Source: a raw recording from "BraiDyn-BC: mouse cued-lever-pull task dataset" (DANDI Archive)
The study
Water-restricted, head-fixed mice learn over 15 sessions to pull a lever with the right forelimb within 1 s of a tone and hold it for a water drop, while the dorsal cortex is imaged through the intact skull.

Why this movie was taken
It is one of many recordings in an open collection linking cortical activity to behaviour during learning; nobody chose it for what it shows. Awake male VGluT1-Cre::Ai162 mouse (VG1-GC#116), training day 3, with GCaMP6s in excitatory neurons (population signal, not single cells). Olfactory bulbs at top, visual cortex at bottom, left hemisphere on the left. Left panel: blue-excited fluorescence. Right panel: blue minus violet dF/F, against each pixel's 25th percentile, -3.4% (black) to +25% (white); some blood-flow signal remains on vessels. Each frame averages 9 raw frames (about 0.3 s); 0 to 59.4 s; scale not recorded. Tones (0.2 s): 3.9 and 26.6 s (rewarded; water 4.6, 27.2 s), 10.9 and 19.7 s (pull too short, no water). Main pull bouts: 4.5-7.6, 11.2-12.8, 20.3-20.9, 27.1-30.8, 36.2-37.6, 45.2-48.6 s, with briefer pulls between. Licks: mainly 4.3-5.1, 11.1-12.1, 19.8-20.6, 26.9-30.0 s. Motion-corrected by the authors; bleaching uncorrected.

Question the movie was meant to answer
How, if at all, does activity across the dorsal cortex vary with tones, lever pulls, licking, water and body movement?

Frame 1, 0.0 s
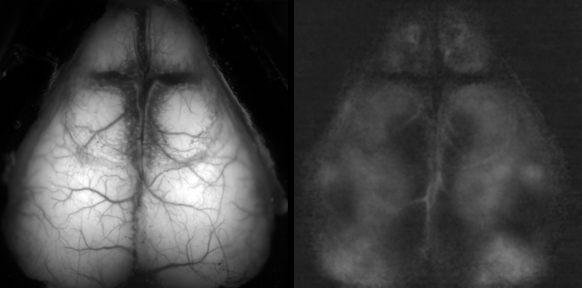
The dorsal cortex of this awake mouse is caught between trials, almost 4 s before the first tone, with modest, uneven excitatory activity rather than silence. GCaMP6s in VGluT1 neurons brightens when spiking and synaptic input let calcium in; each pixel pools many cell bodies, dendrites and axons, and the indicator's decay, lasting around a second, smooths fast events. Thalamic input drives sensory areas, motor areas help command the limb and tongue, and callosal axons link the hemispheres. The right forelimb is controlled mainly by left sensorimotor cortex, so the task can test whether a pull engages that side selectively or both hemispheres, as movement and arousal often do in other mice.

At this moment posterolateral cortex, probably visual areas, is the most active on both sides, somewhat more on the right. Sensorimotor cortex sits moderately above its low baseline, with a small active focus far lateral in the right hemisphere, while medial frontal and retrosplenial cortex along the midline stay near baseline. The near-mirror pattern fits ongoing, shared activity; ambient light, whisking or small movements could contribute. The branching signal along the sagittal sinus and its tributaries is residual blood-flow signal, not neuronal firing. On day 3, the tone's link to pulling is probably still being learned.

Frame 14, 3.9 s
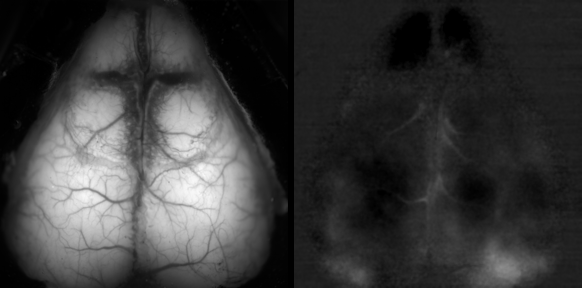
The cortex passes through a brief, shared burst and then goes quiet as the mouse falls still before the trial. By 0.6 s the excitatory neurons of medial somatosensory cortex, probably the hindlimb and trunk areas and perhaps reaching forelimb, become more active in both hemispheres, and the olfactory bulbs rise with them. The burst outlasts 1.2 s more strongly on the left, then fades by 1.8 s. No lever pull or lick is recorded here, but body movement is at its session average, so a postural or leg movement sending touch and body-position input through the thalamus is a reasonable guess; spontaneous activity could look the same.

Body movement then drops to about a third of average. By 2.7 s the same somatosensory patches sit about 2% below their usual low level, and the bulbs fall furthest, to the display floor from about 2.1 s, perhaps because slower or shallower sniffing drives mitral and tufted cells less, though blood-volume changes could contribute. Only posterolateral, probably visual, cortex stays active, strengthening on the right at 3.9 s. As the tone arrives, neither auditory nor left forelimb cortex shows a clear response yet; the returning vessel pattern is residual blood-flow signal.

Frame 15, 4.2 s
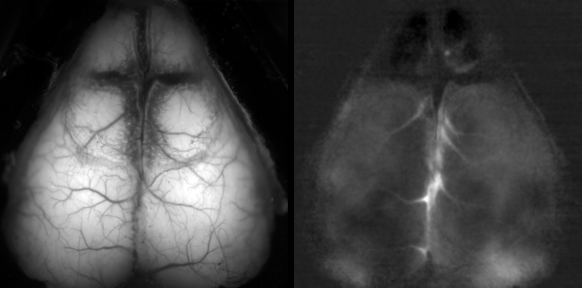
Within about 0.3 s of the tone, nearly the whole dorsal cortex leaves its pre-trial quiet at once. The signal rises by about 5% in both hemispheres over lateral frontal, medial somatosensory and far-lateral sensory cortex, and by about 2% in posterior, probably visual, cortex. The medial somatosensory patches still look relatively low only because they start from the lowest level, so this general lift differs from the earlier hindlimb-and-trunk burst. The nearly symmetric rise shows no left forelimb bias, although the main pull is about to begin. It could combine a response to the tone, rising arousal and preparation to lick and pull; the first licks, at about 4.3 s, fall so close that this frame cannot separate them.

The olfactory bulbs partly recover, perhaps with a change in sniffing. The sagittal sinus and its tributaries change most, but this is not neuronal firing. Bracing or a breathing change may have shifted venous blood this quickly, and a cortical rise this uniform, arriving with the vessel surge, may be partly imperfect blood-flow correction.

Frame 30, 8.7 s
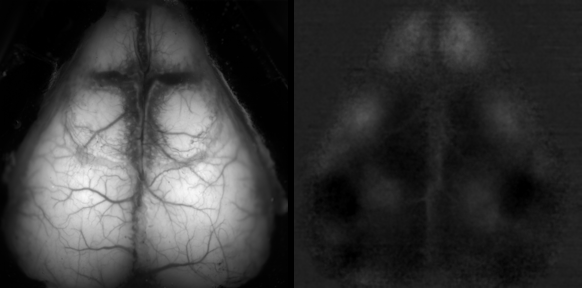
The cortex enters a broad sensorimotor state during the rewarded pull, then leaves it after lever release. By 4.8 s, amid licking and just after water, excitatory neurons are more active in frontal-lateral and somatosensory cortex of both hemispheres, while medial frontal cortex stays comparatively low. Body movement in these two seconds is the strongest of the clip. Activity peaks around 6.0 s in medial somatosensory cortex and is stronger on the right, about 16% against 10%, the same side as the pulling limb. This argues against a simple left forelimb command; bracing by the other limbs and trunk, with touch and body-position feedback, is a reasonable guess. It outlasts the main lick bout, weakens slowly, then collapses between 7.8 and 8.7 s, soon after release at 7.6 s.

Paired lateral frontal foci, perhaps mouth or forelimb sensorimotor cortex, persist longest. Lateral patches, probably barrel cortex, slip just below baseline from about 6.6 s and dip furthest at 8.7 s, as the rest collapses; less whisking or delayed, incompletely corrected blood flow could contribute. The bulbs are still near their pre-tone low at 4.5-4.8 s and recover only as the main licking ends. They were already low before any lick, so licking did not start this low; sniffing or blood volume may have changed earlier.

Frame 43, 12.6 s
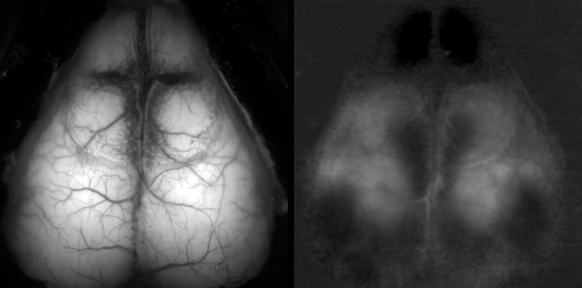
The mouse enters the same broad sensorimotor state without earning water, so reward is not needed to evoke it. At 9.9 s, before the tone and with no lever pull or lick recorded, excitatory neurons in medial somatosensory cortex, probably hindlimb and trunk areas, become active on both sides, more on the right, perhaps with a postural shift; by 10.8 s this has fallen to half or less. After the tone at 10.9 s, licking and pulling begin almost together, and by 11.4 s frontal-lateral and somatosensory cortex rise bilaterally. The right lateral areas, near forelimb and mouth cortex, peak near 12.0 s as licking ends, while the left side and both medial somatosensory patches keep climbing, so that by 12.6 s, with the pull still on, the two hemispheres are almost equal. Medial frontal cortex remains low. Again, no clear left forelimb bias emerges; tone, movement and arousal cannot be separated. In other mice, limb somatosensory cortex was also generally the region most informative about coming lever pulls (PMC9671502).

The probable barrel areas do not join, staying within about 1% of baseline. The bulbs stay high at 11.4 s but are at the display floor by 12.3-12.6 s, which breaks any simple link between their recovery and the end of licking. Altered sniffing or delayed blood-volume change remains possible.

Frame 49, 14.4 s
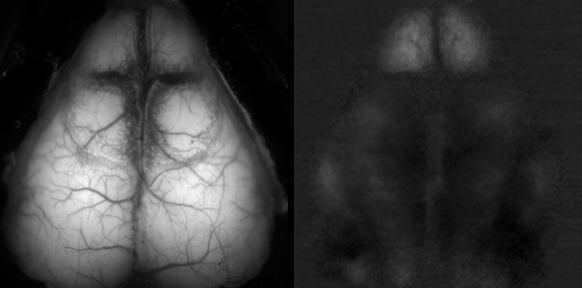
The sensorimotor state winds down after lever release, as it did after the rewarded pull, so its ending does not depend on water. Release comes at 12.8 s, yet excitatory neurons in medial somatosensory and frontal-lateral cortex still look strongly active at 12.9 s. Activity then falls in both hemispheres, fastest from 13.5 to 14.1 s, and is near baseline by 14.4 s. Loss of the pull and its postural input probably ends the drive, while GCaMP6s decay stretches the fall. Weak frontal foci and small far-lateral foci, perhaps mouth or whisker sensory areas, outlast the rest, paired at first but mainly on the left by 14.4 s.

The olfactory bulbs do the opposite, rebounding from their low within about 0.6 s, lateral parts first and the left ahead, while cortex is still active. They therefore do not simply follow cortical state; resumed sniffing is a reasonable guess, but bulb blood volume or movement could contribute. Posterolateral, probably visual, cortex dips below baseline from 13.2 s, through reduced activity or delayed blood flow.

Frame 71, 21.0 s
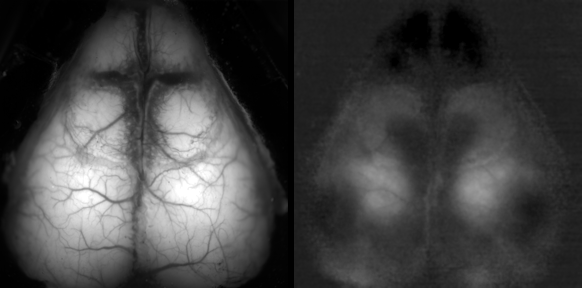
The mouse enters the broad sensorimotor state twice, first without any tone. A brief right-forelimb pull at 15.7 s and licks at 16.0-16.2 s are followed by activity in medial somatosensory and frontal-lateral cortex on both sides, peaking near 16.8 s. Near probable forelimb cortex the left hemisphere reaches about twice the right (14% against 7%), the side expected for a right-limb command or feedback, though the mouth area is also stronger on the left. By 17.7 s this has largely faded.

The cortex is quiet again by 18.9 s, and at 19.8 s, just after the tone and as licking begins, it still shows little response. Probable visual cortex on both sides rises briefly around 20.4 s. By 21.0 s, just after the short, unrewarded pull, both somatosensory patches are strongly and almost equally active, while medial frontal cortex stays low and the probable barrel areas stay near baseline. This timing favours movement and its feedback over the tone alone.

The olfactory bulbs stay raised through the untoned burst but are deeply low at 21.0 s, so brief licking and pulling need not lower them; altered breathing may matter more. The sinus signal surges at 16.2 and 19.8 s, each time around pull or lick onset, consistent with bracing shifting venous blood, so it is not tone-specific.

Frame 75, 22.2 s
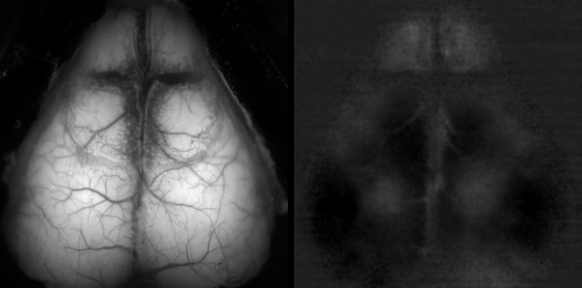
The sensorimotor state winds down for a third time after lever release, again without water. Frontal-lateral excitatory neurons quieten first, losing most of their activity by 21.6 s, while both medial somatosensory patches are still clearly active. These shrink mainly between 21.3 and 21.9 s, the two sides together, and remain only weakly active at 22.2 s. Loss of motor drive before sensory and postural input settles could explain this order, but a larger initial calcium rise would also take longer to decay.

The probable barrel areas, which sat near baseline while their neighbours were active, now reach a deep dip on both sides at 21.9-22.2 s, about a second after release, and medial frontal cortex also falls below baseline. This lag makes delayed, incompletely corrected blood flow more plausible, though halted whisking remains possible. The sinus signal only begins to return at 22.2 s, by about 1%, too little to read as bracing. The olfactory bulbs rebound within 0.6 s, repeating their earlier opposition to cortex, perhaps as sniffing resumes.

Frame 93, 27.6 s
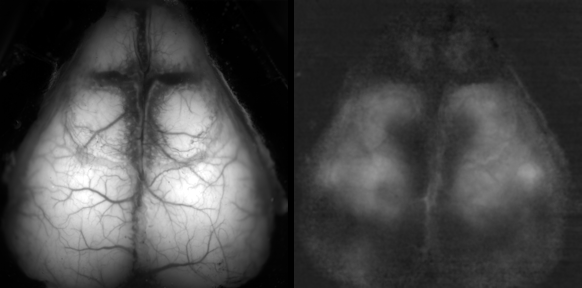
The cortex cycles through uncued states before the rewarded pull returns it to its broad sensorimotor state. Around a short uncued pull at 22.8-23.2 s, excitatory neurons in medial somatosensory cortex become active again, more on the right, so another brief pull recruits both hemispheres. As body movement drops to about a third of average, activity moves by 24.0-24.9 s to posterolateral, probably visual or auditory, cortex, and somatosensory areas fall below baseline by 24.9 s. Midline frontal-retrosplenial cortex is slightly raised around 24.3 s, the reverse of its low state during pulls; similar opposition is known in resting mice, though blood flow could contribute.

At 26.7 s, as the tone plays, sensorimotor cortex is still quiet. By 27.6 s, after licking, pulling and water begin, it is strongly active in both hemispheres, with no left forelimb bias. A bright far-lateral right focus, perhaps mouth or whisker cortex, fits licking.

The olfactory bulbs peak near 23.4 s, with the pull, and are back at baseline by 24.9 s as the mouse quietens. In awake mice, bulb output activity follows sniff timing (PMC3610170), so slower sniffing could explain the fall, but breathing was not recorded.

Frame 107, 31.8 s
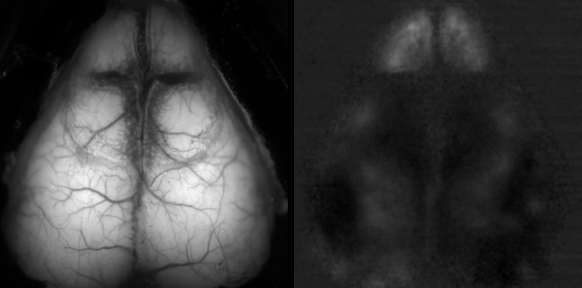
The lick-and-pull state peaks and then comes apart in sequence as the mouse finishes drinking and releases the lever. At 28.2 s, frontal-lateral and medial somatosensory excitatory neurons are strongly active in both hemispheres, and a left far-lateral focus has joined the right one, at first slightly the brighter. The left then holds on longer, so by 29.4 s it is the stronger; by 30.3 s, just after the main licking ends, the right has faded and the left has halved, which fits mouth or tongue sensory cortex. Frontal cortex weakens alongside, while medial somatosensory cortex stays active with the pull still on, suggesting limb and postural feedback persists. It fades mostly after 30.9 s, once the lever is released at 30.8 s, leaving faint lateral frontal foci at 31.8 s.

The probable barrel areas stay near baseline during licking, apart from a shallow right dip around 29.7-30.3 s, and dip deeply only after release, by 31.8 s, as somatosensory activity collapses. Delayed blood flow or halted whisking would both fit that order.

The olfactory bulbs fluctuate during licking, then rise strongly by 31.2 s. Their lows at 27.9, 28.8 and 29.7 s fall in a stretch of weak sinus signal; breathing alters oxygenation in cortex and bulb in other mice (PMC6893036), so breathing-linked blood signal may contribute alongside sniffing.

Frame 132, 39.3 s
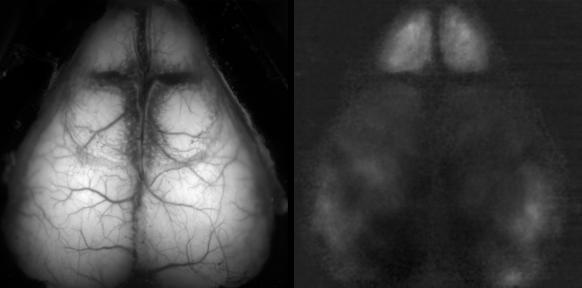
The cortex shows that pull length does not set its strength, and that a gentle pull can leave a one-sided trace. After quiet at 33.0 s, licks at 33.5 s and a momentary pull at 33.8 s are followed by strong bilateral activity in medial somatosensory cortex, about 9% at 33.9-34.2 s; by 35.4 s only a small right patch persists. During the longer uncued pull, at 36.9 s, activity is broad and bilateral but only about half as strong, again without left forelimb bias.

The bright far-lateral foci of drinking are not evident in this pull, which includes a single lick contact at 36.5 s; sustained drinking may be what drives them. The deep barrel-area dip and bulb collapse are also absent, so neither is inevitable with pulling.

From about 37.2 s activity shifts to paired posterolateral bands, probably auditory or lateral visual cortex, while the bulbs rise, perhaps with sniffing. During another pull at 38.8-39.5 s, with little body movement, a modest focus develops near left forelimb somatosensory cortex, about 5% at 39.3 s against 1% on the right. This is the side expected for the right limb, so whole-body bracing may hide such a bias in larger bouts; one weak event cannot prove it.

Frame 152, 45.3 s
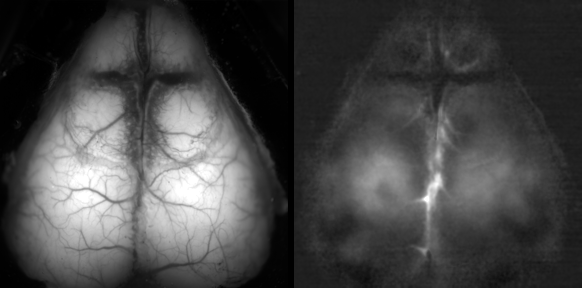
The nearly still cortex switches briefly into its posterior-midline state, then returns to the sensorimotor state as licking and an uncued pull begin. At 41.4 s, with no tone and body movement near its lowest, excitatory neurons across posterior, probably visual, cortex jump to about 20% in both hemispheres, almost equally. Midline frontal-retrosplenial strips rise with them while medial somatosensory cortex lies slightly below baseline, repeating the opposition seen near 24 s with a far larger posterior surge but a shallower somatosensory dip. A momentary pull is recorded at 41.7 s, after the rise, so it did not start it. A spontaneous shared event is likely; a light change or eye movement is possible. The signal halves within 0.3 s, fast for GCaMP6s, and parts of posterior cortex later dip below baseline, so delayed blood flow may be sharpening its end.

By 45.0 s, with licks at 45.0-45.4 s and the pull starting at 45.2 s, medial somatosensory cortex rises on both sides, slightly more on the left at 45.3 s. The left excess is small, and the patch is mainly probable hindlimb-trunk cortex bordering forelimb, so it is weak evidence for a forelimb command. The sinus signal surges too, consistent with bracing. The bulbs sink to baseline by 41.4 s and well below it at 44.4 s, again before any main pull.

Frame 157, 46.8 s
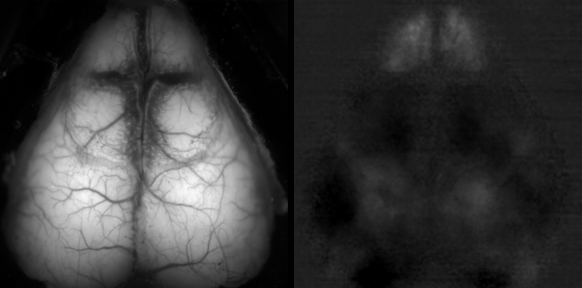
The sensorimotor state collapses while the mouse is still pulling, so holding the lever does not sustain it. Excitatory neurons in medial somatosensory and frontal-lateral cortex stay active in both hemispheres until about 45.9 s. Frontal cortex then fades first, and by 46.8 s only weak somatosensory patches remain, almost 2 s before the main bout ends. The drive probably comes mostly from starting the movement, with its licks and postural shift, and adaptation to steady limb input is also possible. The initial left bias reverses to the right by 46.2 s, further weakening it as evidence for a right-forelimb command. Posterolateral, probably visual, cortex rises only briefly at 46.2 s.

The probable barrel area dips deeply, mainly on the left, just as somatosensory activity collapses. This is the timing seen after earlier releases, but here the lever is still held, so release itself is not the trigger; blood flow trailing the activity, or reduced whisking, remains possible. The olfactory bulbs surge by 45.9 s and peak at 46.2 s as the sinus signal fades, so sniffing and breathing-linked blood flow cannot be separated.

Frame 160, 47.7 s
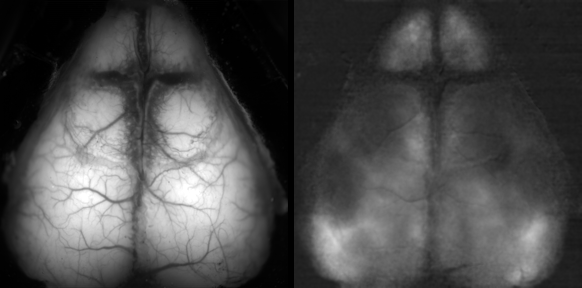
The cortex switches into its posterior-midline state while the mouse is still in the pull bout, so this state does not belong only to rest. Body movement averages above its session mean, unlike at the stiller moments near 24 and 41 s. Excitatory neurons remain quiet at 47.1 s. By 47.4 s posterolateral cortex, probably lateral visual or auditory, begins to rise on both sides, with a weak medial frontal strip, and by 47.7 s it is strongly active in both hemispheres. The midline frontal-retrosplenial strip joins, more on the left. No tone or lick accompanies it; a movement within the bout, an arousal change, an eye movement or a spontaneous shared event is possible, with callosal or common thalamic input perhaps pairing the sides.

Medial somatosensory cortex rises with it, to about 9% at 47.7 s, as high as in many pull bouts, instead of dipping as at 41.4 s, so the opposition is not fixed. Lateral frontal and far-lateral sensory cortex lag on both sides. The olfactory bulbs dip slightly at 47.1 s, then brighten, rather than fading as at 41.4 s. The vessels also stand out, so blood-flow signal may contribute to the diffuse lift, but less readily to the regional peaks.

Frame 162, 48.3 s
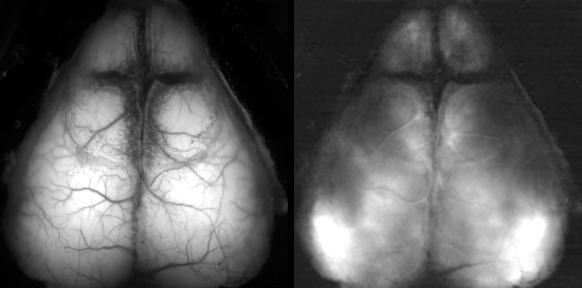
The posterior-midline state builds into a near-global event before the pull bout ends at 48.6 s. Excitatory neurons in posterolateral cortex, probably lateral visual or auditory areas, strengthen at each step and reach the display ceiling by 48.0 s in places and widely on both sides by 48.3 s, so their true peak is hidden. Midline frontal and medial somatosensory cortex climb alongside rather than one after the other, somatosensory to about 18%, which further weakens the idea that the two states exclude each other. Posterior cortex leads them by no more than about one 0.3 s frame.

Shared thalamic or neuromodulatory drive, spread by long-range and callosal axons, could recruit the areas nearly together, though GCaMP6s also accumulates signal during sustained firing. No task tone accounts for it. Body movement is rising to one of the clip's highest levels, so a strong whole-body movement is the leading candidate; self-made sound or eye movement remains possible. Lateral frontal and far-lateral mouth cortex stay comparatively low, near 3-5%, while posterior barrel cortex joins the rise, so the event is broad but not uniform. The olfactory bulbs weaken only slightly, while sinus and vessel signal grows, so blood flow may inflate the midline.

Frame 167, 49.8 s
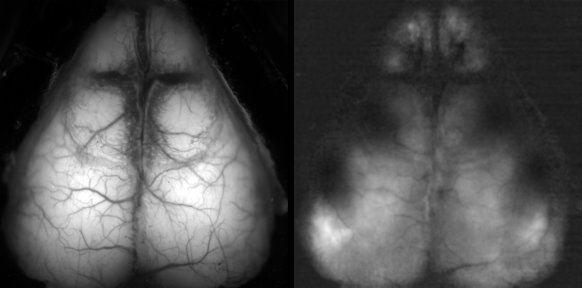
The near-global event passes its peak around lever release at 48.6 s and unwinds unevenly, while body movement is still among the clip's strongest. Excitatory neurons in right posterolateral cortex leave the display ceiling by 48.9 s and fall quickly; the left stays at or near it until about 49.2 s. What survives on each side is a compact lateral focus, probably auditory or lateral visual cortex, still stronger on the left at 49.8 s. Midline frontal cortex fades faster, losing more than half its signal by 49.8 s, while medial somatosensory cortex fades most gently, losing about a quarter to a third. Synchronous recruitment therefore does not mean synchronous shutdown. GCaMP6s decay explains some of this tail, but continuing movement and postural input, with another short pull from 49.7 s, probably sustain it. Sinus signal fluctuates while the regional decline is smooth, so blood flow alone is unlikely to drive it.

Lateral frontal and far-lateral sensory cortex, least active beforehand, instead sink back to baseline by 49.2-49.5 s on both sides. Reduced whisking, inhibition or delayed blood flow could contribute. The olfactory bulbs recover by 48.6 s, then their posterior-medial parts dim from 49.5 s while other patches stay raised, so they are not acting as one unit.

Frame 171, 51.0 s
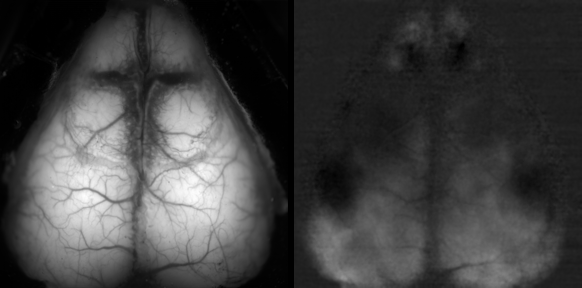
The near-global event finishes unwinding from front to back as body movement falls below average, leaving posterior, probably visual, cortex as the last clearly active region. Midline frontal cortex, already well below its peak, reaches near baseline by 51.0 s, and medial somatosensory cortex follows. The compact lateral focus, stronger on the left, dims by 50.7 s into a broader, more even posterior signal on both sides. Fading input plus GCaMP6s decay probably explains most of this. The drop from 50.7 to 51.0 s, however, is abrupt and shared by cortex and bulbs, so a blood-flow or breathing-linked component probably adds to it; decay alone should slow rather than speed up.

The far-lateral sensory areas, probably mouth and anterior barrel cortex, sink about 1-2% below baseline at 51.0 s, more on the left, roughly a second after the last short pull ended at 50.0 s, while lateral frontal cortex stays near baseline. The two therefore need not share one cause; delayed blood flow or prolonged whisker stillness could produce the lateral dip. The posterior-medial bulbs darken at 50.1 s, recover by 50.7 s and darken again, perhaps with breathing.

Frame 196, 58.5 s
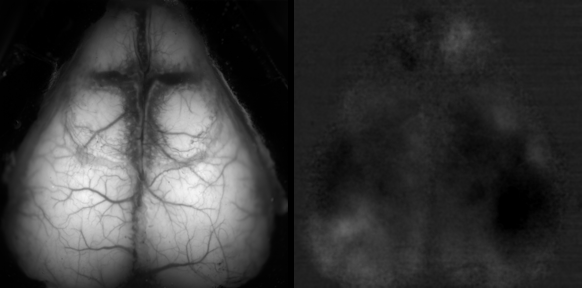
With no tone or licks and the mouse mostly still, the cortex drifts between states, is stirred by brief pulls, and ends with its hemispheres out of step. By 52.2 s the lateral, probably barrel and auditory, areas rise while the olfactory bulbs sit at the display floor on both sides. Sniffing and whisking often go together in rodents, so stillness fits poorly as the cause of both this bulb low and the earlier barrel dips. Excitatory neurons in posterior, probably visual, cortex were already rising before a momentary pull at 53.1 s and peak at 53.1-53.4 s on both sides; by 54.6 s medial somatosensory cortex is deeply low, perhaps without limb or postural input.

The right posterior side fades by 55.5-56.1 s. Somatosensory cortex recovers from a pull at 55.4-55.8 s and rises further, with the sinus signal, around a pull at 57.2 s as body movement returns, so movement is the simplest cause. The bulbs rise with it, so the bulb-cortex opposition I described is not consistent.

By 58.5 s, as the mouse quietens, right posterolateral cortex is deeply below baseline while a left posterior focus persists. Callosal coupling does not enforce symmetry; local inhibition, reduced input or delayed blood flow could explain the one-sided dip.

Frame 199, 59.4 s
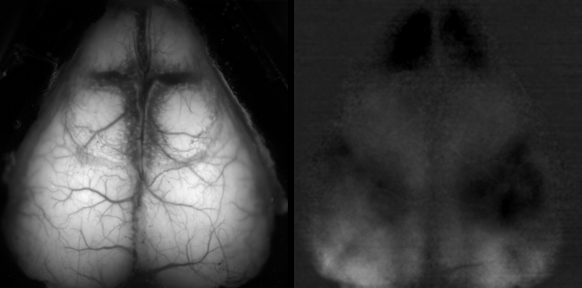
The hemispheres come back into step as posterior cortex activates on both sides, with no tone, pull or lick and little body movement. The right posterolateral dip first spreads forward into the probable barrel area at 58.8 s, where a weaker left dip mirrors it, then shrinks to a small core by 59.4 s. Excitatory neurons in the most posterior, probably visual, cortex brighten on the left first and on the right mainly at 59.4 s, so the one-sided state was brief. Callosal or shared thalamic input could restore the pairing; fading inhibition or recovering blood flow could also lift the dip. Frontal cortex rises only faintly.

The olfactory bulbs fall below baseline by 59.1 s and keep falling to the last frame, the left well ahead of the right. They had also faded, though only to baseline, around posterior activity near 24.9 and 41.4 s, each time with the mouse almost still. A shared change in arousal and breathing is a guess, but the bulbs brightened during posterior activity at 47.7 s, in a moving mouse, so the link is not fixed.

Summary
Excitatory neurons across this mouse's dorsal cortex move together between a few broad states, probably paired across hemispheres by callosal and shared thalamic input. In the sensorimotor state, frontal-lateral and medial somatosensory (probably hindlimb-trunk, bordering forelimb) cortex activate on both sides while medial frontal cortex stays comparatively low. It accompanied lick-and-pull bouts (about 4.8-7.8, 11.4-13.5, 20.4-21.6, 27.6-30.9 s), rewarded or not, and uncued pulls: strongly around brief ones (16.8, 23.1, 33.9 s), weakly at 36.9 s and briefly around 45.3 s. It also appeared at 9.9 s without any recorded pull or lick, and was nearly gone by 14.4 and 31.8 s, after release.

In the second state, posterior, probably visual or auditory, cortex rises, sometimes with midline frontal-retrosplenial cortex. It came mostly when the mouse was almost still (24, 41.4, 53 s). The exception was a near-global event at 47.4-48.6 s, late in a pull bout and with strong body movement, which unwound by 51.0 s. Further drift followed, with brief pulls: the hemispheres diverged at 58.5 s and posterior cortex was paired again by 59.4 s. GCaMP6s decay stretches every fall, and residual blood flow may deepen the dips.

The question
Partly. Body movement is the best-supported correlate: in 2 s bins, medial somatosensory activity followed the load sensor on both sides (correlation about 0.8), while probable visual cortex did not (about 0.1). Somatosensory cortex also followed movement in four other recordings, two from this mouse. Pulling neither fixed its strength (36.9 s) nor sustained it (46.8 s). No consistent left forelimb bias appeared, and the right was stronger in the first rewarded pull, but the left was about twice the right after the brief pull at 15.7 s and stronger during the gentle one at 38.8-39.5 s. Tone effects are unresolved: activity rose broadly at 4.2 s, but little at 19.8 or 26.7 s. In another mouse, missed tones gave no consistent cortical change. Far-lateral foci during drinking (27.6-28.8 s) suggest a licking contribution. In this mouse two days later, licking after a missed tone, without a pull, still brought the bilateral state. Water was unnecessary; a subtler reward signal cannot be excluded. Four trials, overlapping events and no body video prevent finer separation.

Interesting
1. The near-global event at 47.4-48.6 s lifted posterolateral, midline frontal and medial somatosensory cortex almost together; posterior cortex led by no more than about a frame. It coincided with the second-highest body movement of the clip, so movement or arousal is the likely cause, but not every strong movement did this (4-6 s). Confidence is high in the breadth, moderate in the cause; the ceiling hides the peak. Test: pupil, face and body video with unclipped traces across sessions.

2. The olfactory bulbs swing strongly, sometimes against cortex (floor at 12.6 and 52-55 s, high at 14.4 and 39 s), sometimes with it (47.7, 57.3 s). Sniffing, arousal or blood flow could explain this; confidence is low, and the display floor hides the depth. Test: nasal airflow recording, with a calcium-insensitive fluorophore control.

3. Probable barrel cortex dips about a second after sensorimotor activity falls (8.7, 21.9, 31.8, 46.8 s), the last with the lever still held, and a right posterolateral dip stood alone at 58.5 s. The lag fits delayed blood flow, but stilled whiskers or local inhibition remain candidates; I am confident of the dips, not that they are neuronal. Test: whisker video, separate blue and violet traces, and electrodes or interneuron imaging.

